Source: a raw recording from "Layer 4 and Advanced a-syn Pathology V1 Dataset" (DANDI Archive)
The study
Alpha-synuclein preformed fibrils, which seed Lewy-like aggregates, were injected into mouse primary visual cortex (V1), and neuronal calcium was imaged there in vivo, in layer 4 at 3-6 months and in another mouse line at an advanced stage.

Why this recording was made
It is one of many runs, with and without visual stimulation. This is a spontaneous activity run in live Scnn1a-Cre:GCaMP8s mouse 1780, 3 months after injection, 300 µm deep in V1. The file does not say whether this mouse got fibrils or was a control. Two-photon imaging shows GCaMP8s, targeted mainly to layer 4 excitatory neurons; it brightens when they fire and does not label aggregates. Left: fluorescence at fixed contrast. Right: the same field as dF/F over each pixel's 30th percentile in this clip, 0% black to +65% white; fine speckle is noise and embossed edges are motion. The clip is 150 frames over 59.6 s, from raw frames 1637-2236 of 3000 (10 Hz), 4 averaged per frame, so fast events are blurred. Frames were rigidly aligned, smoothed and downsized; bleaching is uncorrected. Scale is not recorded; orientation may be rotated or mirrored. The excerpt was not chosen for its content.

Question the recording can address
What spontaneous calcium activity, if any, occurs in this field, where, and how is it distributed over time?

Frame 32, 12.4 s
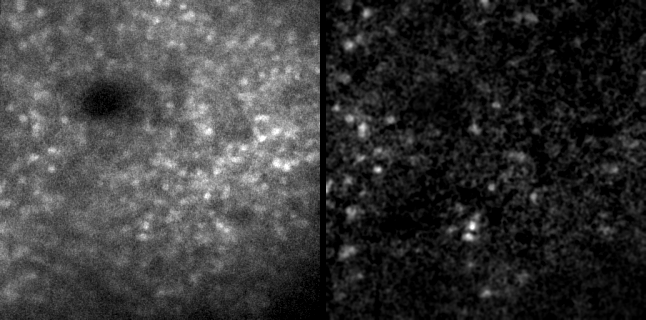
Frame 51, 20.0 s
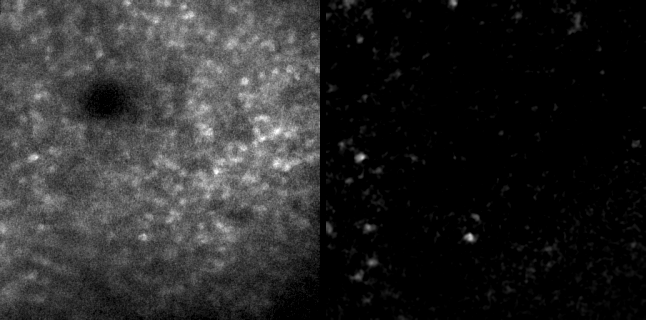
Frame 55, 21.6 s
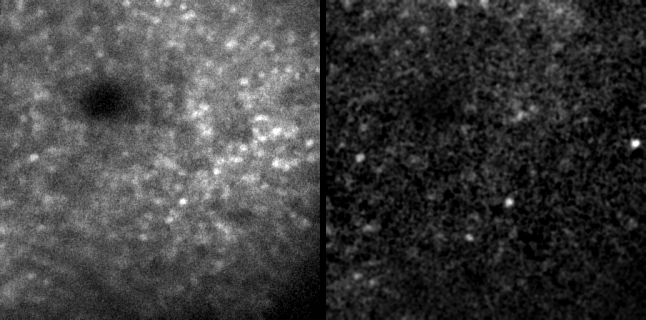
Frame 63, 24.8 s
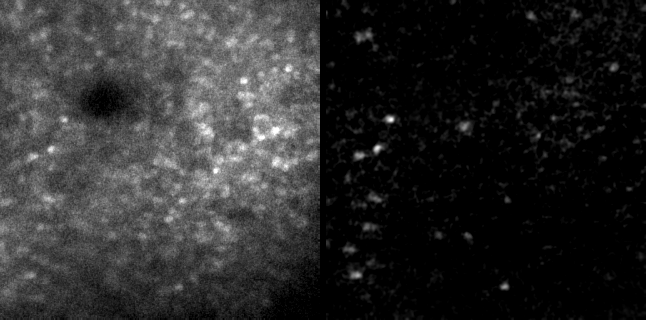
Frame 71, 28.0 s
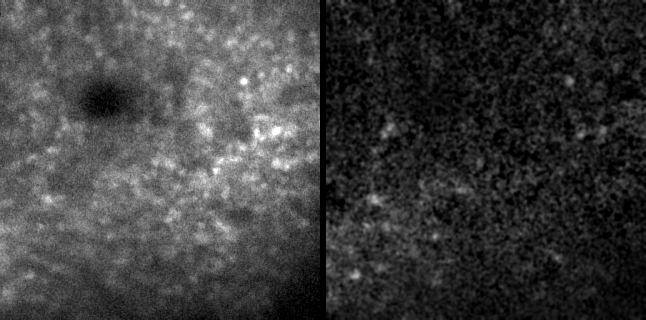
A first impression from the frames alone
Two sets of sources alternate over tens of seconds: a border set dominates about 7-27 s, the row set is present at 0-3.6 s and returns from about 30 s. Seen: between about 6.8 and 27.2 s a set of small sources along the vessel-side border stays weakly to moderately raised at fixed positions. Several appear in nearly every sampled frame for ten seconds or more, even in the dark frames at 20.4 and 25.2 s. The row set, visible at 0-3.6 s, is missing through this period, returns at about 30 s at the same positions and stays prominent at 42-44 and 47-59 s. The notes describe each group but not this slow exchange. Established: GCaMP8s should not hold a plateau this long after one burst. Inference: either the local circuit moves between two assemblies on a tens-of-seconds scale, perhaps with arousal, or a small axial shift brings different cells into focus. The softened tissue at 28-30 s, just when the sets exchange, keeps focus a serious rival and could mean some 'activity' here is position. The return of one border-set cell at 34.8-35.6 s argues against focus as the whole cause.

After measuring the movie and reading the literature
Brain spots exchange brightness between two tissue jerks
In one minute of spontaneous activity in a mouse's visual cortex, 17 of 207 measured spots were brighter and 19 dimmer during one 20-second period that began and ended with small jerks of the tissue; changed firing explains part of it better than focus does, but a change of focus cannot be excluded.

Whether firing or focus caused this exchange cannot be settled here, because the record has no depth stack and no behaviour. What is seen is one block, at about 5-28 s of one 60 s clip, in which the pattern of bright layer 4 sources differs from what follows and repeats between odd and even frames at r=0.93.

Of 207 automatically found sources, 17 are significantly brighter and 19 dimmer in the block, against about 10 expected by chance; the other 171 do not pass. The left strip leans up (7 up, 3 down of 41) and the row area down (1 up, 9 down of 42), but signs mix and weights are not clustered. Nothing recurs: the opening resembles the final segment at r=0.04, so the first reader's 'alternate' is too strong.

The tissue's three largest lateral steps, at 4.4, 28.0 and 28.8 s, sit on the block's edges. Much of the exchange is immediate: 47% of the border rise and 62% of the row fall come within about 2 s of the first step, and 92% of the row rise follows the second. Row dynamics (10 sources) fit one depth variable. These results favour focus.

The border set favours firing. Its 14 sources need at least three components where simulated single-depth motion needs two, and they switch on from 4.8 to 13.6 s, well beyond onset noise in 11 of 14. The largest jolt itself does not move brightness along the block map (r=0.03). The simulation assumes one depth variable for the whole field; tilt was not modelled. I put firing as the main cause at about 50% and focus at about 38%, with a mixture likely.

Processing: integer alignment hid the steps, four-frame averaging blurs fast events and makes steps look gradual, and the excerpt holds one block only, so recurrence over the 3,000 raw frames is untested. The dF/F baseline and clipping do not make the effect, which is present in the left panel with 0.1% clipped pixels. Sets chosen on the difference exaggerate it.

Slow shared components occur in 5 of 5 other movies, this exchange in none shown, and motion-linked pattern change in 4 of 6. The nearest paper opened, PMC9512619, reports active and depressed neurons around fidgets in visual cortex, layer 4 included. What would be new is the 20 s duration, from a single event. PMC7318612 documents the focus confound in V1. I score it low.

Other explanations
1. Axial shift as the main cause: about 38%. For: steps at both edges, large immediate changes, row dynamics that fit one depth variable, position offset. Against: border dynamics and onset spread do not fit one depth variable; real cells firing inside a shifted plane could give both, so a mixture is likely. Vessel contrast is flat (0.33-0.345), but has no positive control and is insensitive to small shifts.
2. Lateral misregistration: about 3%. Tile shifts agree to about 0.2 px and the sets survive subpixel correction.
3. Bleaching, baseline or clipping: about 2%. Both signs occur, the effect is in the linearised left panel, and clipped pixels are 0.1% overall, at most 6% in one row source.
4. Chance grouping of independent slow bursts: about 7%. 36 of 207 against about 10 expected, but only one block.
5. Fibril effect: not testable; injection status is not stored.

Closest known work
Nearest: PMC9512619 (passages opened): in awake mouse visual cortex including layer 4 and Scnn1a, fidgets evoke active (12%), phasic (13.9%) and depressed (21.3%) neurons, similar over layers and areas. Same: mixed signs around movement. Differs: filmed behaviour, many trials. Left as new: only the roughly 20 s duration of one block, unconfirmed.
PMC5766587 (passages opened): anti-correlated ensembles at slow timescales of several seconds in mouse S1 slices. Differs: in vitro electrodes, ensembles separated by layer.
PMC7318612 (passages opened): axial shifts of several microns in awake V1 change brightness and confound locomotion effects. Differs: boutons, depth measured with vessel dye; larger structures change less.
PMC5030095 (passages opened): V1 layer 2/3 and 4 locomotion responses depend on context; excitatory cells largely non-responsive in darkness. Differs: running measured.
PMC8643497 (passages opened): raised spontaneous and whisking-linked activity in fibril-seeded S1 layer 2/3; no slow opposed sets in the passages read.
PMC10060165 (passages opened): jGCaMP8s half-decay about 0.2 s in a fly visual assay; multi-second elevation needs continued activity or a non-activity cause.
PMC8376248 (not opened, abstract only): V1 layer 2/3 ensembles over weeks.

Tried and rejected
Border as a territory: rejected. Full return to the opening state: not supported. My earlier argument that the row fades with a 2 s time constant rather than jumping is withdrawn: 62% of its fall is within about 2 s of the step, and an exponential fit does not separate a blurred step from decay. Faster fluctuation in the favoured epoch (14/14 border, 10/10 row) is withdrawn as evidence: sources were selected on brightness, and a source brought into focus also fluctuates more. Motion-coefficient maps do not match the block (at most 0.08 in 32-60 s; 0.23 for x motion inside the block), but repeat between halves at only 0.02-0.13, so they decide nothing. Wrapped residual motion in checks was replaced by edge-line reconstruction. High-pass correlation of set brightness with motion is at most 0.14, which does not test slow drift. Depth matching to the other run of this mouse was not done: different field. A check failed on a software argument.

